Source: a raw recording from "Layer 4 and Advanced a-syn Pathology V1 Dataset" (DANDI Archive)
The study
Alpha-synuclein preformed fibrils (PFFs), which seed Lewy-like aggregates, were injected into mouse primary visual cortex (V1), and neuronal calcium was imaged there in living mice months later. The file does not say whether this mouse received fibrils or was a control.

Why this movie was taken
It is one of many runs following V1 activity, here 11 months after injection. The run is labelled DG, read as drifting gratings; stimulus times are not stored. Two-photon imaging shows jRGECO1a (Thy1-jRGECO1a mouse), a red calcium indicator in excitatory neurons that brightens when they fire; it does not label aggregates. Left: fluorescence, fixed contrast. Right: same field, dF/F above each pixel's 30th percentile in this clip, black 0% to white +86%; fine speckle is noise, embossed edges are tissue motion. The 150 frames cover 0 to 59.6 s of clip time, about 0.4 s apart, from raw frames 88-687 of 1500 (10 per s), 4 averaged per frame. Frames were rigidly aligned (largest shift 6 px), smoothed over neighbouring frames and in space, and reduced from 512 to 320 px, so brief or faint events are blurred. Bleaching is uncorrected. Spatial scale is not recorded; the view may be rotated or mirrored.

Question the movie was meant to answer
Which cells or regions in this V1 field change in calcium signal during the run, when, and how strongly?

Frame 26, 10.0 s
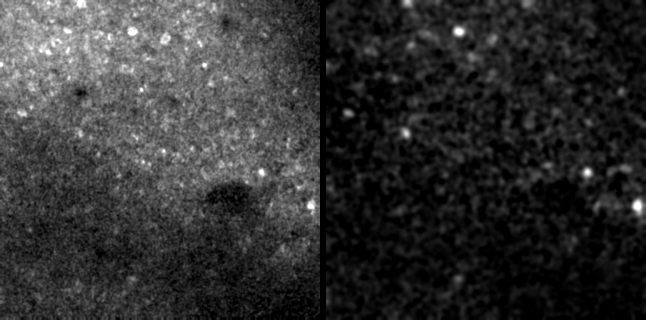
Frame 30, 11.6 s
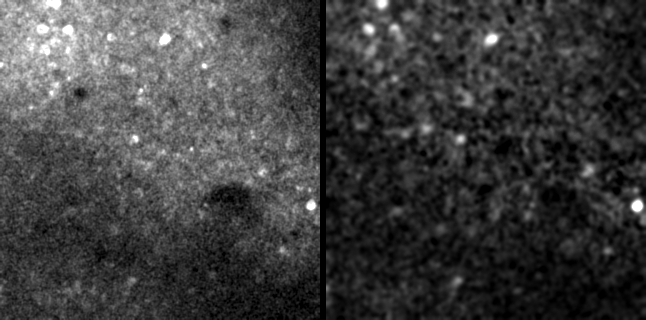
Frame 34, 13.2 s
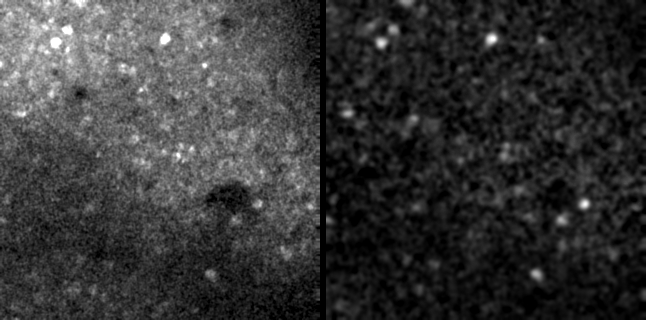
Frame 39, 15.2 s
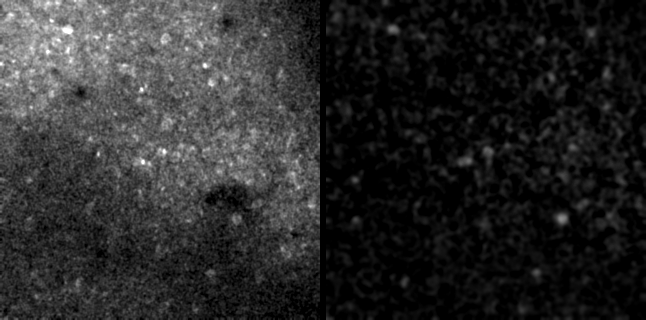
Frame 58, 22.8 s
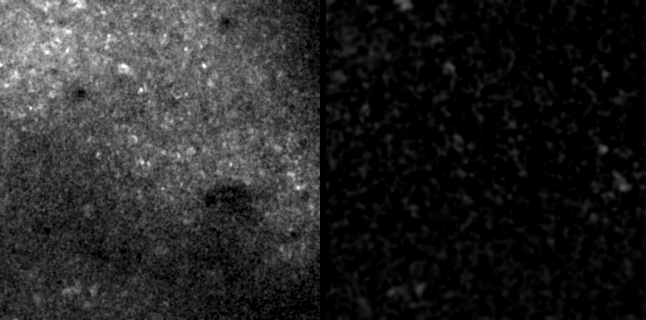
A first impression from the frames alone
A long-active ensemble replays about 40 s later in a similar order. Seen: at about 10-15 s and again at 50-55 s, the same margin neuron, upper pair and upper-middle neuron stay near the scale limit for seconds, followed by the opposite-margin site and a soma below the vessel. Tissue structure departs from its usual pattern both times. The following cycles also share sites: an upper-left and a mid-field cell at about 16.8 and 56.0 s, then early-group cells at about 19 and 59 s. Inference: shared members in the cycles after the displacement weaken a pure change-of-plane explanation and favour a repeated stimulus sequence or network state, with movement or arousal prolonging firing. Established: locomotion raises V1 visual responses in other mice (PMC5030095).

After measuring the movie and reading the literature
One V1 cell group recurs 40 seconds later
Many of the same mouse visual cortex cells lit up in two long episodes 40 seconds apart, only loosely in the same order and with the tissue looking altered the same way both times, which most likely reflects two similar bouts of movement or arousal, though no behaviour was recorded.

What cannot be tested comes first. There is no running, pupil, stimulus or depth record, so the cause of these episodes is untested. The test for a shared firing order, run on the cells that matter, came out weak.

V1 activity here follows a 4 s rhythm, presumably the gratings. Twice, at frames 24-42 and 124-142, a longer episode is superimposed. Of 165 distinct cell-like sites, 47 are active in the first and 39 in the second; 22 are shared, against 11.1 by chance. This is the best-matched pair of windows in the movie and does not depend on a few bright cells. The first reader was right that one group comes back 40 s later.

The order is less secure. Fourteen of the 22 shared sites recur 97-103 frames apart, against 7 by chance, but their rank correlation is 0.39, and 3 of 27 other window pairs do as well. The last two named sites swap places.

Tissue structure departs from normal in the same way both times. A change of plane can make cells appear together, as known for running mice (PMC7318612). Only 5 of the 22 shared sites peak outside the displaced frames both times, and 11 are never active otherwise. Yet the other 11 also fire in the usual plane, and the 64 of 165 sites active outside the episodes match better (0.41) than the rest (0.24). I infer real firing plus displacement. The flanking frames support this only partly: two pairs are exceptional, others lie at the 94th-98th percentile. A vessel-like streak that I thought sharpened does not.

A ten-cycle stimulus sequence is not favoured: with displaced frames removed, ten-cycle similarity is not higher than at other lags. The cycle just after matches modestly; others are negative or change sign. My earlier lag-drift argument failed. None of 5 other movies has a 40 s diagonal; planted repeats were easily found in four, poorly in one. One mouse has an irregularly recurring state.

Processing could not create the recurrence 100 frames apart: averaging four raw frames and smoothing link only neighbours. But rigid alignment cannot correct depth, the edge is padded at 131-137, baseline projection turns structural change into apparent activity, blurring limits timing, and the 60 s excerpt contains one pair only.

Two similar movement or arousal bouts are the best account, about 60%. The nearest paper opened, PMC9512619, shows fidgets evoking cell-specific, trial-stable responses across visual cortex. Little is left as new. Nothing bears on alpha-synuclein.

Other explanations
1. Plane displacement alone. About 20%. For: residual structure matches; 46% of the darkest 1% of pixels in episode 1 are in the darkest 5% in episode 2, vs 14% in a control difference; 11 of 22 shared ROIs are never above threshold outside; upper-pair cell (42,28) has an outside maximum of 0.11. Against: the 64 ROIs active outside carry the stronger match. A z-stack or structural channel would decide and is not available. The one vessel-like streak measured does not change (ratio 0.84 and 0.86 in the episodes, 0.83-0.85 outside), so it gives no support to displacement.
2. Stimulus sequence repeating every ten 4 s cycles. About 12%. For: 4 s population rhythm; lag close to ten cycles; cycles 41/141 and 11/111 rank 1st and 2nd in one version. Against: 11/111 is -0.07 in the other version, 21/121 is -0.10 to -0.17, 51/151 (cut by the clip end) -0.13 to 0.03; without displaced frames the 100-frame lag gives 0.023 vs 0.017-0.091 at lags 10-90. The stimulus log is missing. The apparent lag drift is not significant (1 frame, 95% interval 0 to 2), so it does not count against a clocked stimulus.
3. Network replay without movement, or a pathology-related ensemble. About 8% together. Untestable here; injection status is unknown.

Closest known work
PMC9512619 (opened in passages), nearest: stereotyped fidgets in passively viewing mice evoke phasic, sustained or depressed responses in 47.2% of visual cortex neurons, stable across trials for each neuron. Same: the same cells respond with characteristic time courses each time a nonvisual event recurs. Different: behaviour filmed, 144 sessions, GCaMP6f, no fibril injection. Left as new here: only that one such pair of long episodes is seen with jRGECO1a in a mouse of this study, without behavioural proof.
PMC7318612 (opened in passages): running shifts the V1 focal plane by microns and brightens some structures while dimming others. Same: shared structural change in repeated bouts. Different: synaptic boutons, with running speed and labelled vessels.
PMC5030095 (not opened, abstract): locomotion raises V1 pyramidal visual responses. Different: no ordered episode.
PMC8376248 (not opened, abstract): V1 ensembles recur over weeks. Different: not one long ordered episode.
PMC8643497 (not opened, abstract): cortical dysfunction after striatal fibril seeding. No replay in the abstract.

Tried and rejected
Withdrawn from my first draft: lag drift as evidence against a clocked stimulus (95% interval 0-2 frames), and a vessel streak sharper in the episodes (by eye in a check, not present when measured). Also rejected: a 40 s repeat throughout the clip; a few bright cells driving the match; duplicated ROIs (overlap persists at 165 ROIs); duplicated frames (smallest mean neighbour difference 4.6 grey levels); residual rigid drift (at most 0.5 px). An outlier threshold on structure flagged only frames 1 and 150 in the main movie, so the dips are modest and rest on the residual-similarity map.

